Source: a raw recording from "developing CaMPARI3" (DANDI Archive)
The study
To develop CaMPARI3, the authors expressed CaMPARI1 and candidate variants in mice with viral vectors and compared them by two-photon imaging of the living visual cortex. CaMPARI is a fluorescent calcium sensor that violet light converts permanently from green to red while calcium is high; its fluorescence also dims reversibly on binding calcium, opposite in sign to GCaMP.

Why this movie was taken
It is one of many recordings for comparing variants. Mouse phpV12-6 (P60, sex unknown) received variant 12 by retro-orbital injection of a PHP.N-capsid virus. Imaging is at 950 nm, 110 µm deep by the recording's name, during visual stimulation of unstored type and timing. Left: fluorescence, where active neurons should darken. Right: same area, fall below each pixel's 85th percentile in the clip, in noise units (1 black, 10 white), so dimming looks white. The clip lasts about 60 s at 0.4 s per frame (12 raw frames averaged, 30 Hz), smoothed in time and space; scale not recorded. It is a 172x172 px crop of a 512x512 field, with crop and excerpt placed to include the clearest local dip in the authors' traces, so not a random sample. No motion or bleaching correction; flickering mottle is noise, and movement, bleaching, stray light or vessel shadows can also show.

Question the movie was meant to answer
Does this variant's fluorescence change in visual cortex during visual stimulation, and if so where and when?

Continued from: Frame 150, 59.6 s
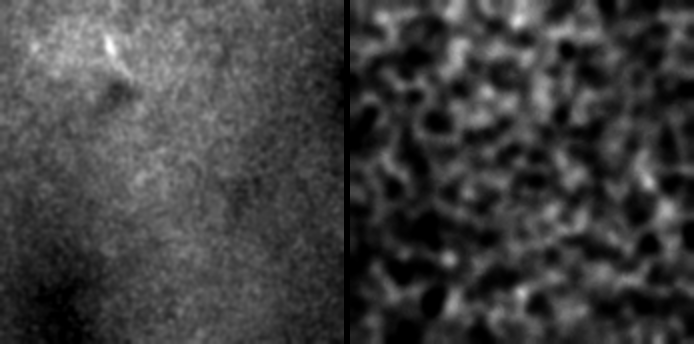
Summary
Neurons in superficial visual cortex carry CaMPARI variant 12. When they fire, calcium enters through voltage-gated channels and NMDA receptors, calmodulin in the sensor binds its partner peptide and the fluorescence dims; as pumps and exchangers clear the calcium, it brightens again.

The dense neuropil loses about 6% of its signal slowly over the minute. On this fall ride brief shared dips of about 1–2% at 1.6–2.0, 12.8, 21, 25, 29.6, 38.4 and 52–53.6 s, with weaker ones near 6.8 and 47.6 s. The clearest, at 12.8 and 38.4 s, reverse within a few seconds, so bleaching can explain the slow trend but not the dips. The map's mesh thickens largely because it compares with the bright early tissue.

One local event clearly exceeds noise. At the margin of the broad dark area, a compact patch begins to dim at about 37 s, is deepest at 38.4–38.8 s (about 9.7% down), has half recovered by 40.0 s and is nearly back by 41 s. A faint compact body, visible only in averaged frames, loses most of its contrast there and regains it. Other local spots, and the changing shapes of the bright process and dark spot, are no larger than noise in still tissue.

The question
The movie answers only partly. Fluorescence does change reversibly. The best evidence for a local response is the dip at 37–41 s, which lasts about 2.5 s at half depth, with a fall and a recovery of similar speed. It is probably a calcium load in a weakly labelled soma or thick dendrite: the margin above and below stays still, other bright structures keep their contrast, and its depth is in the range of visual responses reported for CaMPARI1, about 10% (PMC9871923). However, it happened once, coincided with the deepest shared dip, and the excerpt was chosen to include it. A very local displacement is not excluded. The shared dips could be synchronous calcium entry or blood absorption; sideways movement, at most about 0.3 of a raw pixel, does not track them. Without stimulus times, nothing can be tied to vision, and no permanent conversion is tested.

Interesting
1. The neuropil dims together while no soma stands out. Many dendrites and axons may share input or arousal state, or vessels may absorb more light: plain GFP also dims in visual cortex when gratings appear, following vessel dilation (PMC12119086). Confidence in the shared dips is high, in their cause low. Pupil, running and vessel diameter, with a calcium-insensitive fluorophore in the same tissue, would separate these.

2. The local dip half recovers in about 1.2 s, whereas purified CaMPARI1 releases calcium with a half-time near 2.4 s (PMC6202339). Variant 12 may release faster, brain warmth may speed it, or part of the dip may not be calcium. Confidence is low. Measuring the variant's release rate at 37 °C, and repeating known stimuli at this body, would test it.

3. The round dark spot persists with the bright process against it. It may be a capillary with a neighbouring dendrite, glial process or perivascular cell. Confidence is low. A vascular dye, cell-type labels and an uninjected control would test it. No soma is clear in single frames, perhaps because expression is weak against pooled neuropil; a depth stack would help.

